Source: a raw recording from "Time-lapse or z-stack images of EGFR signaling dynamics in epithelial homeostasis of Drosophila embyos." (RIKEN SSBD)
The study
Living Drosophila embryos, from about stage 10-12 onward, are filmed to ask how EGFR-ERK signalling and contact with the vitelline membrane bear on epithelial integrity. Other recordings use Egfr mutants, laser wounds or cultured fragments.

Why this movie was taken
To view ERK activity and the space around the epidermis together, in one embryo listed as stage 11, at low magnification. No mutation or wound is stated. Rhodamine-dextran (3 kDa) was injected before imaging into the perivitelline space, between epidermis and vitelline membrane. Top (grey): dextran, maximum projection, marking fluid-filled gaps. Bottom: ERK FRET sensor, smoothed YFP/CFP ratio about 3-12 µm under the detected surface; blue low (0.73) to red high (1.36), brightness is YFP intensity. Stacks of 39 planes, 1.61 µm apart; 0.75 µm/pixel. 72 frames, every 5 min, 0-355 min; time 0 is the first frame, not a developmental stage. Thirteen black frames are missing files. No bleaching or drift correction: slow field-wide colour changes and rim colours need not reflect ERK, the ratio is unreliable in dim regions and dextran-filled gaps, and the sensor also responds to Cdk1 in mitotic cells.

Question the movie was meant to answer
Where are the dextran-filled gaps and where is ERK activity high or low, does either change over time, and are the two patterns related?

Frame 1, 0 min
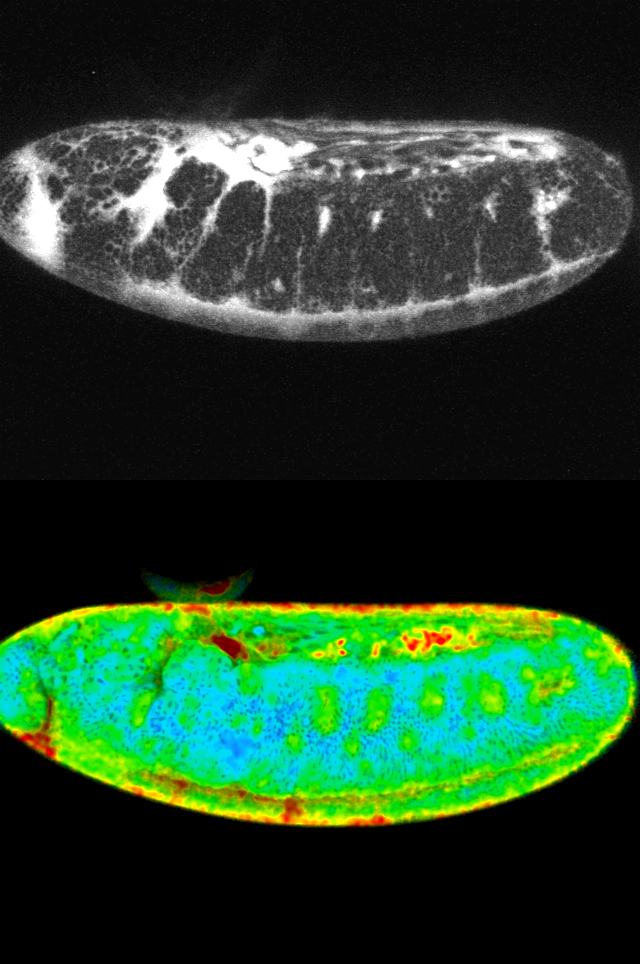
The epidermis of this stage 11 embryo is a single epithelial sheet facing the vitelline membrane across a thin fluid-filled space. In stage 11 embryos generally, the germ band is extended, segments are furrowing, and tracheal placodes are sinking inward. EGFR ligands released from local sources activate ERK in neighbouring cells, supporting tracheal invagination, ventral patterning and survival. The movie asks whether ERK activity and detachment from the membrane share a pattern.

Most of the lateral trunk epidermis appears closely apposed to the membrane, since it excludes dextran. Fluid fills the deep furrows of the head and anterior segments, fainter segmental grooves, the dorsal folds (probably including amnioserosa) and a line along the ventral side. It also outlines many cells in the head, whose apices are probably domed.

A row of slit-like dextran pockets marks what are probably tracheal pits. Cells around them form patches of higher ERK ratio against a low lateral background, so gaps and activity coincide here. Smaller patches lie ventral to them, mostly without obvious pockets; these could be sensory precursors or mitotic groups. The raised ventral band fits known midline EGFR signalling, but the hottest dorsal and rim values overlap gaps or edges and are not trustworthy. One frame shows coincidence, not cause.

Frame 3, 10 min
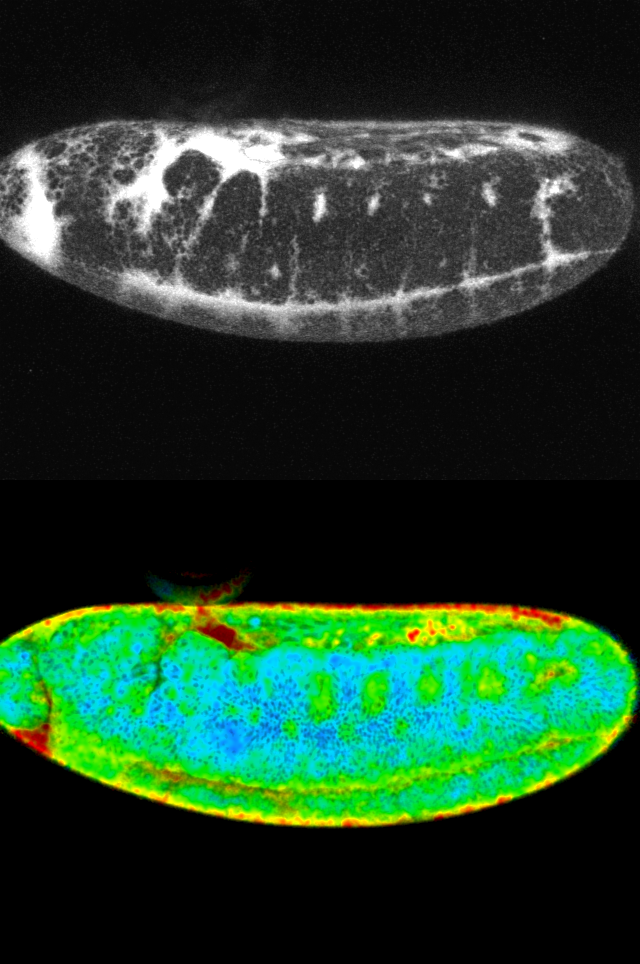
The pattern holds while the embryo appears to roll slightly inside its eggshell. Tracheal pits, ventral dextran line and germ band edge all shift dorsally while the outline stays fixed. This brings more ventral surface into view, with segmental stripes crossing it, and foreshortens the dorsal folds, so dorsal changes could be viewpoint rather than remodelling.

The lateral epidermis remains mostly apposed to the membrane. Each tracheal pit persists as a narrow opening, and its raised-ratio patch travels with it, so the coincidence belongs to the tissue rather than to a fixed optical position. Persistence in whole groups of cells favours sustained ERK signalling over brief Cdk1 responses; the smaller ventral patches also persist, but 10 min cannot exclude mitosis there. Deep fluid around the anterior lobe and ventral line does not bring a matching local ERK rise. The posterior groove becomes a more continuous fluid-filled line, probably as it deepens. The slight general fall in ratio is not interpretable as signalling.

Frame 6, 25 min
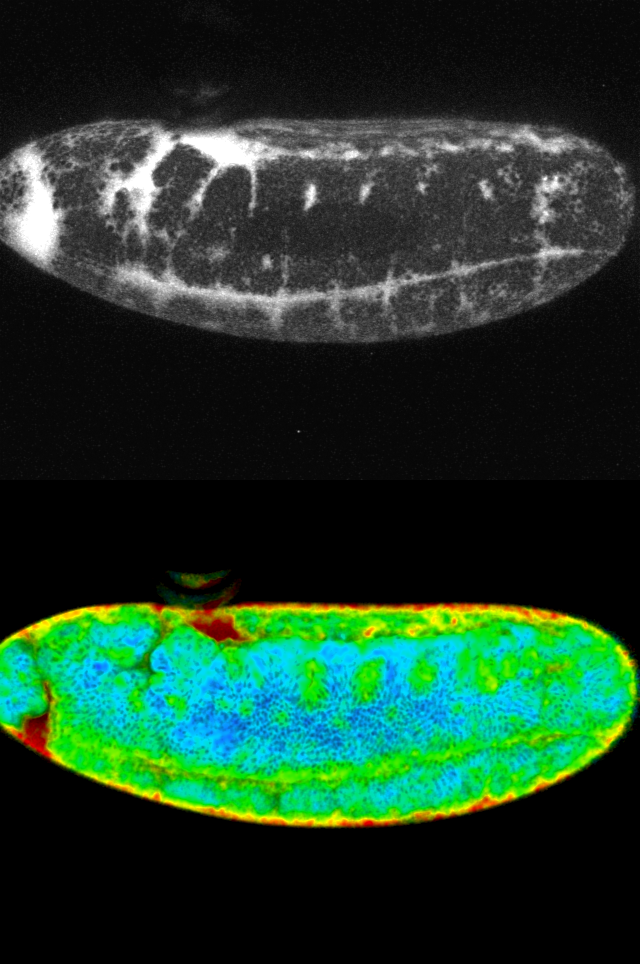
The epidermis is rearranging its contacts with the vitelline membrane cell group by cell group, while the tracheal pits stay open. In an anterior lobe, cells that were individually outlined by dextran lose those outlines over 15-25 min, so their apices have probably flattened back against the membrane. Near the posterior groove the opposite happens: round cells become outlined and the continuous fluid line breaks into patches by 25 min. That weakens the earlier idea of simple deepening there. Mitotic rounding could produce such outlines, but no divisions are resolved.

Neither change brings a clear local ERK rise; the high ratio beside the posterior groove actually declines. The tracheal patches, by contrast, keep their raised ratio around persistent slits, which supports sustained signalling there rather than a general response to detachment. The smaller ventral patches behave differently: their excess over the surrounding cells has dropped to about half or less of its starting value, so they are brief, as mitotic groups or a transient signal would be.

Slight continued rolling displays the ventral segmental grooves better and may explain the shrinking dorsal pockets and weaker dorsal hot spots. The broader lateral fall in ratio remains uninterpretable.

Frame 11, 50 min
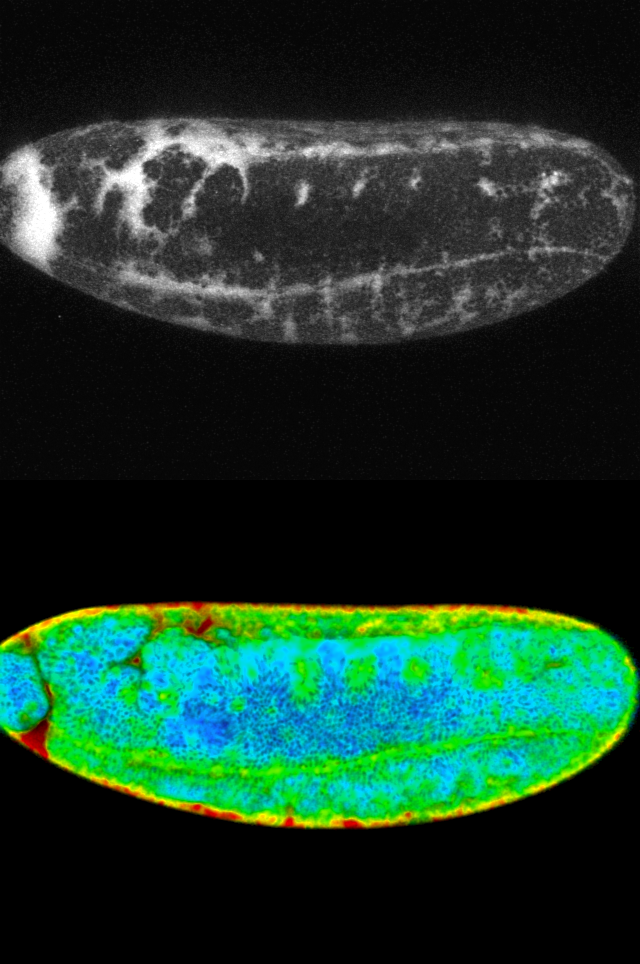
The epidermis is still exchanging contact with the vitelline membrane in local cell groups, while ERK activity holds its main pattern. In one anterior lobe, apparently smooth against the membrane until 35 min, dextran begins to outline cells at about 40 min, and outlines persist at 50 min. Its cells have probably domed apically. Over the same interval the dorsal head loses much of its honeycomb, suggesting reattachment. Asynchronous mitotic rounding, common at this stage, could explain such reversals, but no divisions are resolved and the lobe shows no distinct ratio peak. The posterior groove fragments further.

The tracheal slits stay open, and their anterior three patches remain raised against the low lateral field, so sustained ERK signalling there gains support; the fourth patch becomes more diffuse. The smaller ventral patches have almost vanished, which sets them apart as transient. A small ventral pocket behind the head shrinks without a matching ratio change. Slight further rolling exposes more ventral grooves, so their apparent broadening need not be new detachment. The fading anterodorsal hot spot lies in deep dextran beside a moving droplet and is not evidence of falling ERK.

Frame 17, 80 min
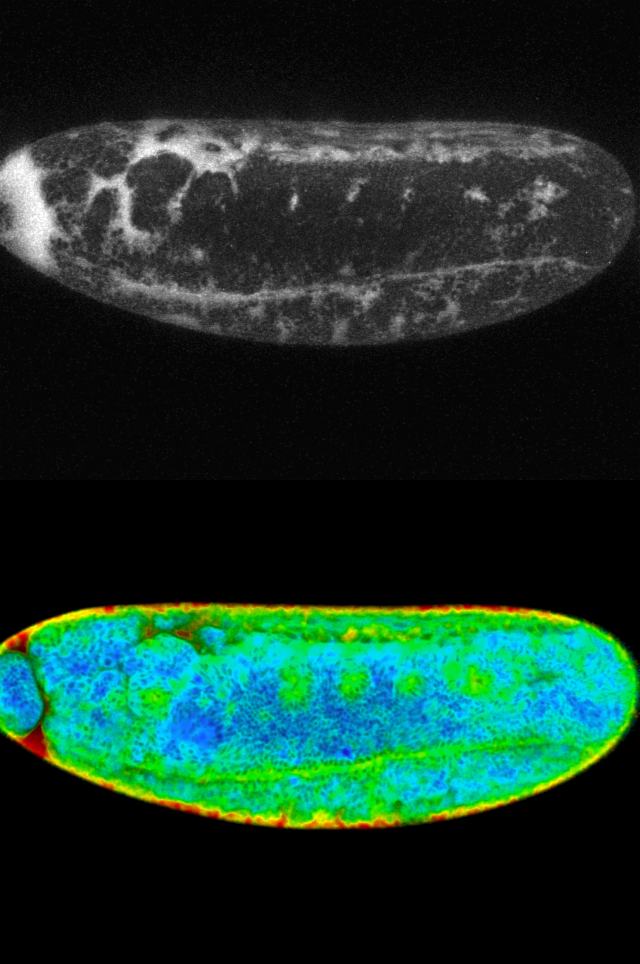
The epidermis is re-settling against the vitelline membrane at both ends of the trunk. The anterior lobe whose cells were dextran-outlined at 50 min loses those outlines gradually from 60 min and is nearly smooth by 80 min, while its bounding furrows stay filled. Its cells have probably flattened apically, so doming there lasted about 40 min. Cells around the posterior groove also lose their outlines, whereas cells nearer the front of the head become more clearly outlined. A passing wave of rounding and flattening fits, perhaps mitotic, but no divisions are resolved.

The tracheal slits narrow but persist, and their cells keep a raised ratio. A more posterior patch sharpens into a compact peak around its own dextran pocket, strengthening the association between pits and ERK. The ventral part of the reattaching lobe also shows a raised patch, so a high ratio does not simply follow detachment.

The slits and the ventral line now shift slightly ventrally, reversing the earlier roll; this may partly explain the less regular ventral grooves and wider dorsal folds.

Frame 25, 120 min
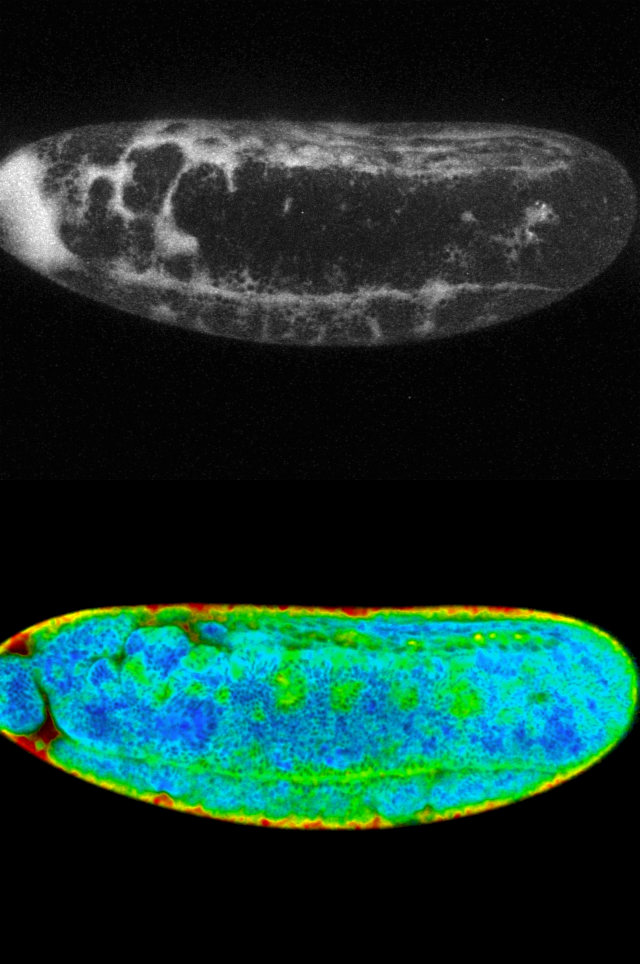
Some tracheal pits are closing at the surface while ERK stays raised around them, so the two patterns begin to separate. The two middle slits lose much of their dextran contrast by 95 min and are only traces by 115-120 min, whereas the most anterior remains a distinct thin slit and a smaller pocket still marks the fourth. All four raised-ratio patches remain, those around the fading slits nearly as strong as before or stronger. The cells have probably drawn these pit mouths together as the tubes sink inward, although deeper lumens may lie out of view. Sustained ERK therefore fits tracheal identity better than an ongoing response to an open gap.

In the head, a furrow between lobes lengthens ventrally and, between 95 and 110 min, opens into a broad fluid pocket, probably as gnathal segments bulge apart. Its neighbouring cells stay low in ratio, so this detachment brings no clear ERK rise. Round cells also become dextran-outlined beside the ventral line.

The ventral line and dorsal germ-band edge shift ventrally, so the wider dorsal folds may reflect further rolling; germ-band retraction is not evident.

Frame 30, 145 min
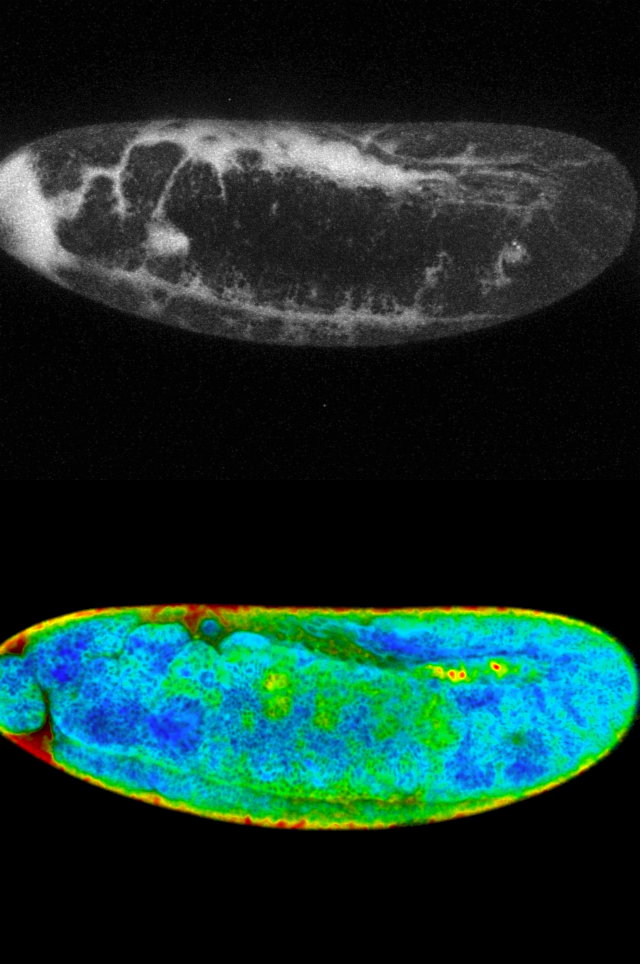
The germ band has probably begun to retract. The first tracheal patch moves slightly toward the head, while the fourth moves further and ventrally, so the row shortens by roughly a tenth; rigid rolling would not bring the patches closer together. The pocket near the posterior groove also travels ventrally and forward, as expected when tissue swings around the posterior pole. The earlier widening of the dorsal folds may therefore partly have been early retraction rather than rolling, although the ventral line still shifts ventrally.

Behind the head, the dorsal folds merge from about 130 min into a broad fluid wedge, probably over amnioserosa uncovered as the germ-band tail withdraws. A new groove connects with the posterior ventral line at 130-135 min, and the head pocket rounds up.

The first tracheal slit persists with raised ERK, while the other patches grow diffuse. The groove lies near the posterior edge of this raised region, but low-ratio cells still border the head pocket. Intense dorsal spots sit beside fluid-filled folds and remain untrustworthy.

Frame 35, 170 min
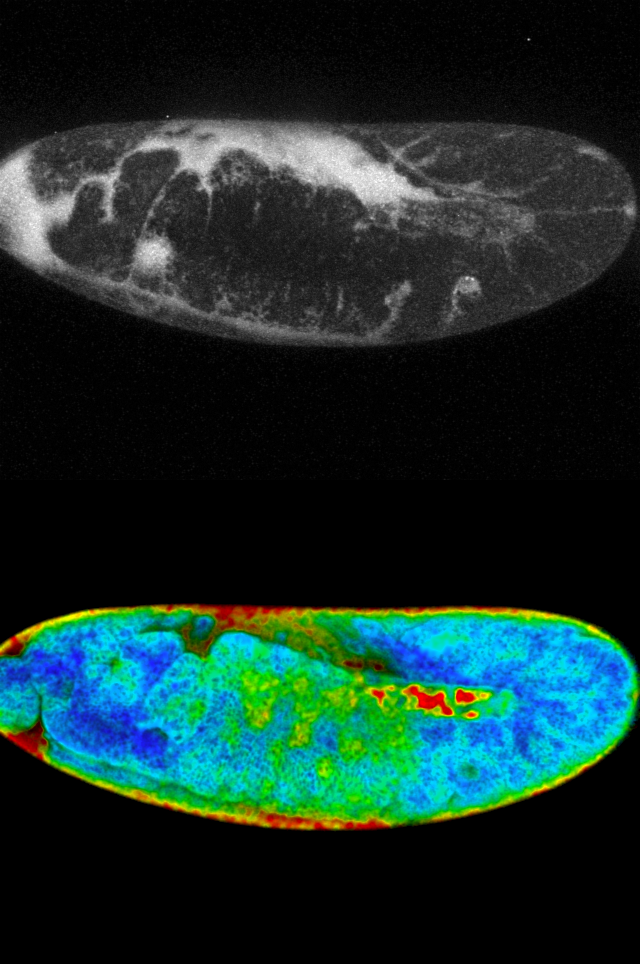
Germ-band retraction is now well supported. In 25 min the dextran pocket nearest the posterior pole travels roughly 40 µm ventrally and toward the head, while the first tracheal slit moves only about a third as far. That gradient cannot come from rigid rolling. Tail grooves now fan around the posterior pole, as expected of segments turning the corner, and the dorsal fluid wedge broadens behind the head, probably over exposed amnioserosa.

From 155 min, cells along the anterior dorsal trunk edge become individually outlined by dextran, so their apices have probably domed away from the membrane, without a clear ratio rise.

The first tracheal slit persists faintly while ERK rises across the lateral trunk, mostly in apposed epidermis. The midlateral ratio climbs by nearly 0.1 while the tail's falls slightly, so this is a regional rise and not a field-wide shift. The strongest change is a strip between trunk and tail, probably a lateral arm of amnioserosa, whose high-ratio area grows steadily in dextran-textured tissue. Its bright YFP argues against simple dimness. In a companion embryo at twice the magnification, however, the high ratio in this tissue sits in round bodies a few micrometres across rather than in whole cells, so yolk granules beneath the thin sheet could mimic ERK activation.

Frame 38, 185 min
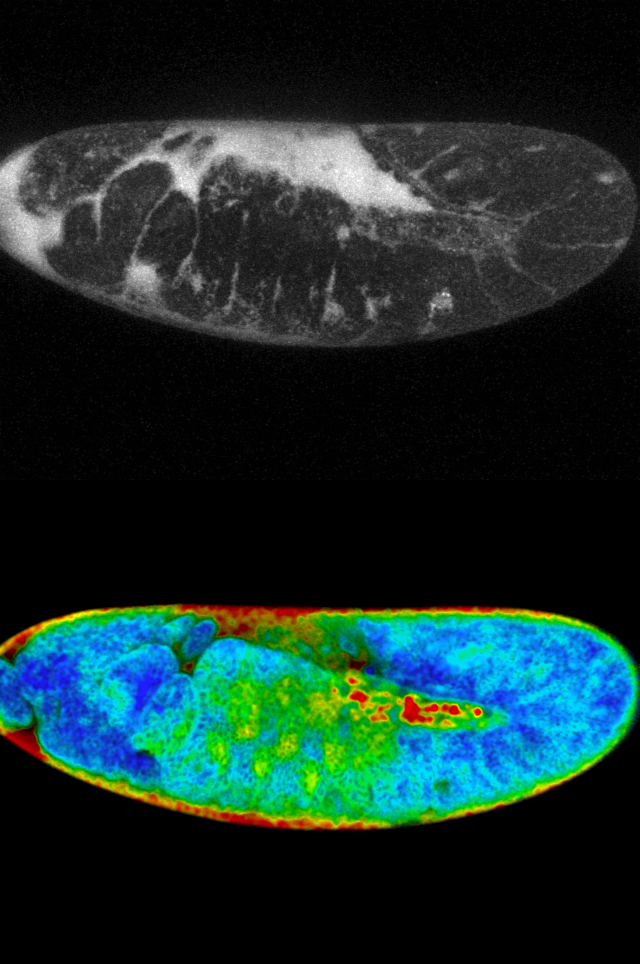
Germ-band retraction continues, and the trunk epidermis is folding into segments as it shortens. The dextran pocket nearest the posterior pole travels roughly another 20-25 µm ventrally and toward the head in 15 min, while the tail grooves curve further around the pole. By 185 min, short regularly spaced dextran clefts cut the ventrolateral trunk, and the notch behind the last head lobe has become a continuous furrow. These are probably deepening segmental grooves, although a slight ventral roll, also suggested by the sinking head pocket and ventral line, improves their visibility.

The lateral ERK field keeps rising, by nearly another 0.1 in ratio while the tail stays level, and it resolves into several compact patches at near-segmental spacing. Most lie between or beside the clefts, so groove detachment does not predict high ERK. Tracheal cells or EGFR-induced lateral groups such as oenocyte precursors could explain them; the movie cannot identify them.

Dextran-outlined cells extend further back along the dorsal trunk edge without a distinct ratio rise. The probable amnioserosa strip stays high and remains ambiguous.

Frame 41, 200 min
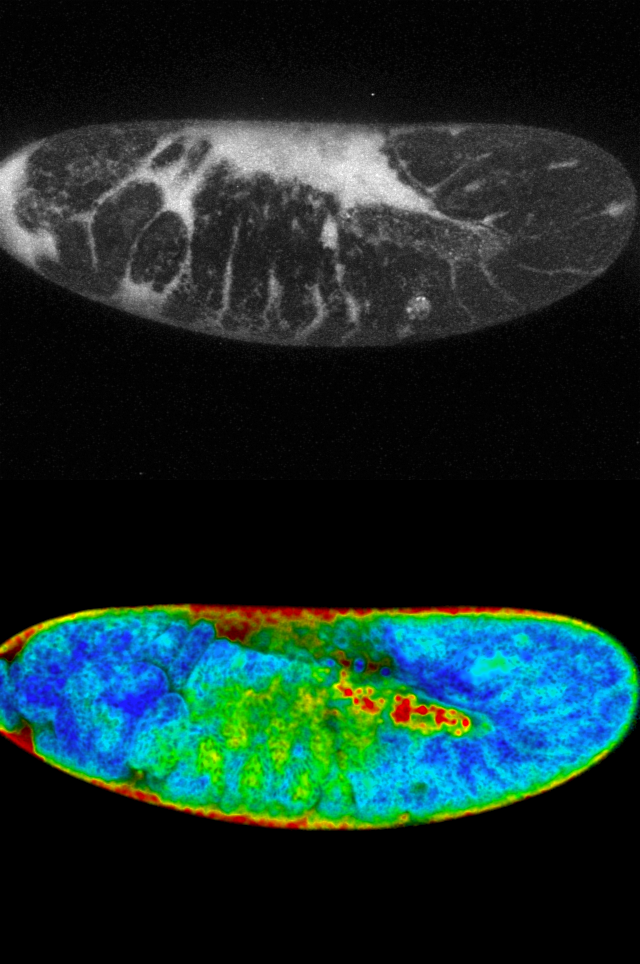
Germ-band retraction continues, and the trunk grooves lengthen into segment boundaries. In 15 min the tail's dorsal edge withdraws about 20 µm toward the posterior pole, extending the fluid wedge behind it, while the pocket nearest the pole travels almost as far toward the head along the ventrolateral flank.

The foremost trunk cleft joins its dorsal fragment by 190 min and then widens. The pocket where trunk meets the probable amnioserosa strip elongates from 190 min and links with the cleft below it by 200 min. Separate stretches of each boundary thus fold inward and merge, probably through apical constriction of boundary cells. Along the dorsal trunk edge, the cell outlines give way to short dorsoventral slits, so the earlier doming was partly transient there. The last head lobe gains dextran outlines without a clear ratio rise.

Raised-ratio patches lengthen dorsoventrally and lie mainly between grooves. Detachment again fails to predict high ERK, although fluid-filled grooves cannot be read reliably. The amnioserosa strip stays high.

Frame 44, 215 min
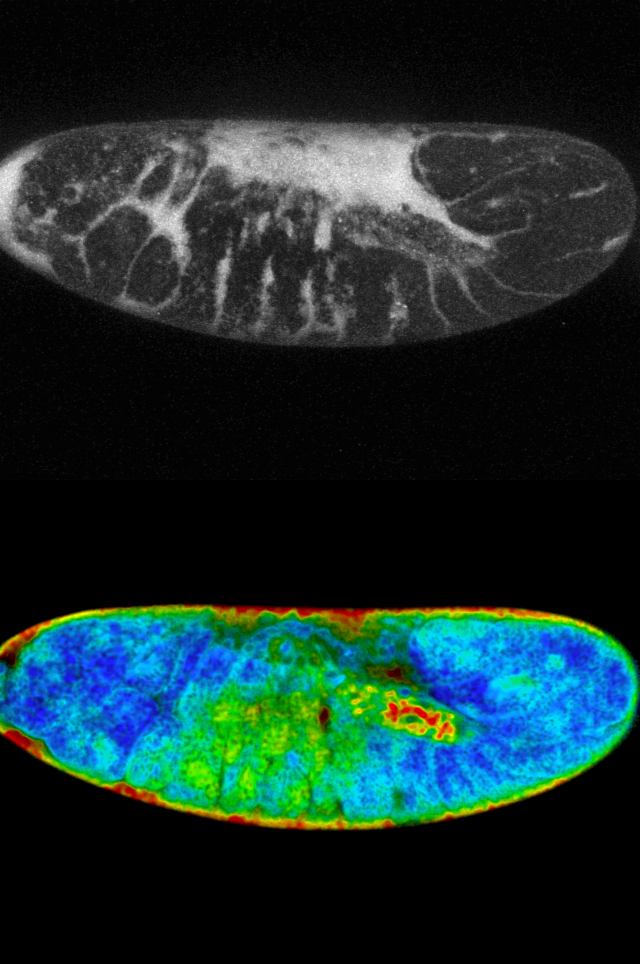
Germ-band retraction continues: in 15 min the tail's dorsal edge withdraws about 20-25 µm, and the pocket nearest the pole travels some 15 µm toward the head. This pocket lengthens dorsoventrally from about 205 min, so it probably marks another segmental groove forming as that tissue rounds the pole.

The anterior grooves widen, and short slits strengthen along the dorsal trunk. A band of apposed cells still separates most slits from the ventral clefts. The link below the pocket beside the amnioserosa strip also weakens, so the joining reported at 200 min was not lasting there. Cells in the last head lobe lose their outlines and have probably flattened; the shrinking pocket below them may have closed or rolled from view.

Compact raised-ERK patches persist between the ventral clefts, while the slit-bearing dorsal trunk looks lower in ratio, arguing further against detachment predicting high ERK. The probable amnioserosa strip remains dextran-textured, but its high-ratio zone shrinks from its anterior end; declining activity or changed sampling depth could explain this.

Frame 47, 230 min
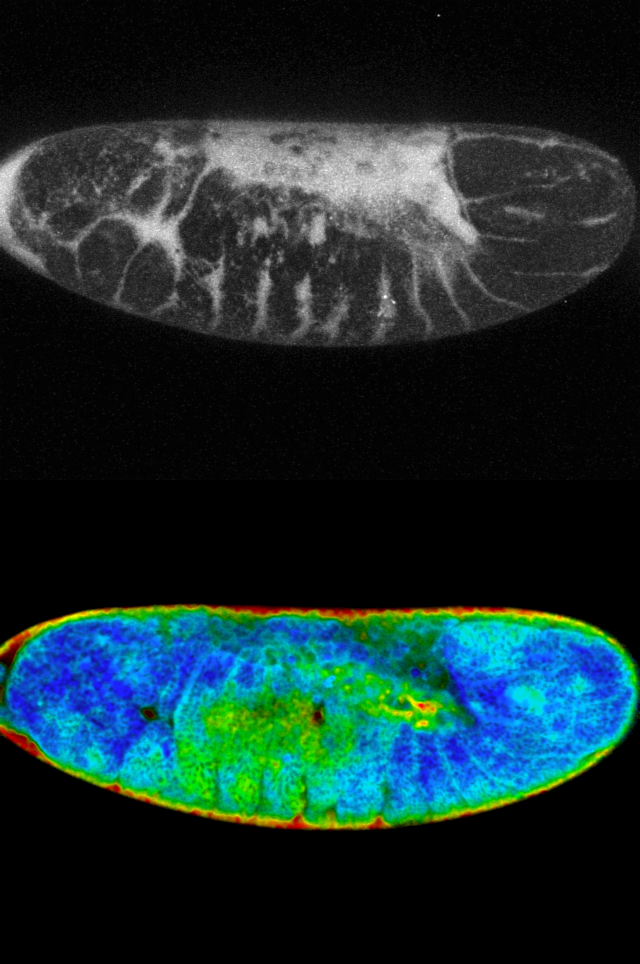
Germ-band retraction continues at about the same pace or slightly faster. The tail's dorsal edge withdraws roughly 25-30 µm in 15 min, while the pocket nearest the pole moves about 10 µm toward the head. By 225 min this pocket is a long dorsoventral cleft, supporting its identity as a segmental groove. The tail grooves open dorsally into the fluid beside a shortening amnioserosa strip. Small dextran-free islands multiply in the dorsal wedge, where amnioserosa cells or underlying yolk probably bulge against the membrane.

The foremost trunk cleft shortens dorsally and broadens, with dextran-outlined cells beside it. Two more posterior clefts, joined ventrally at 215 min, separate by 225 min, so local reattachment continues alongside folding.

Raised ERK merges into a more continuous midlateral band, and the ventral patches soften. This band includes apposed cells but also reaches the lower dorsal slits, so the earlier contrast between slits and raised ERK was overstated. The amnioserosa hot spot shrinks further, but movement and sampling depth remain possible causes.

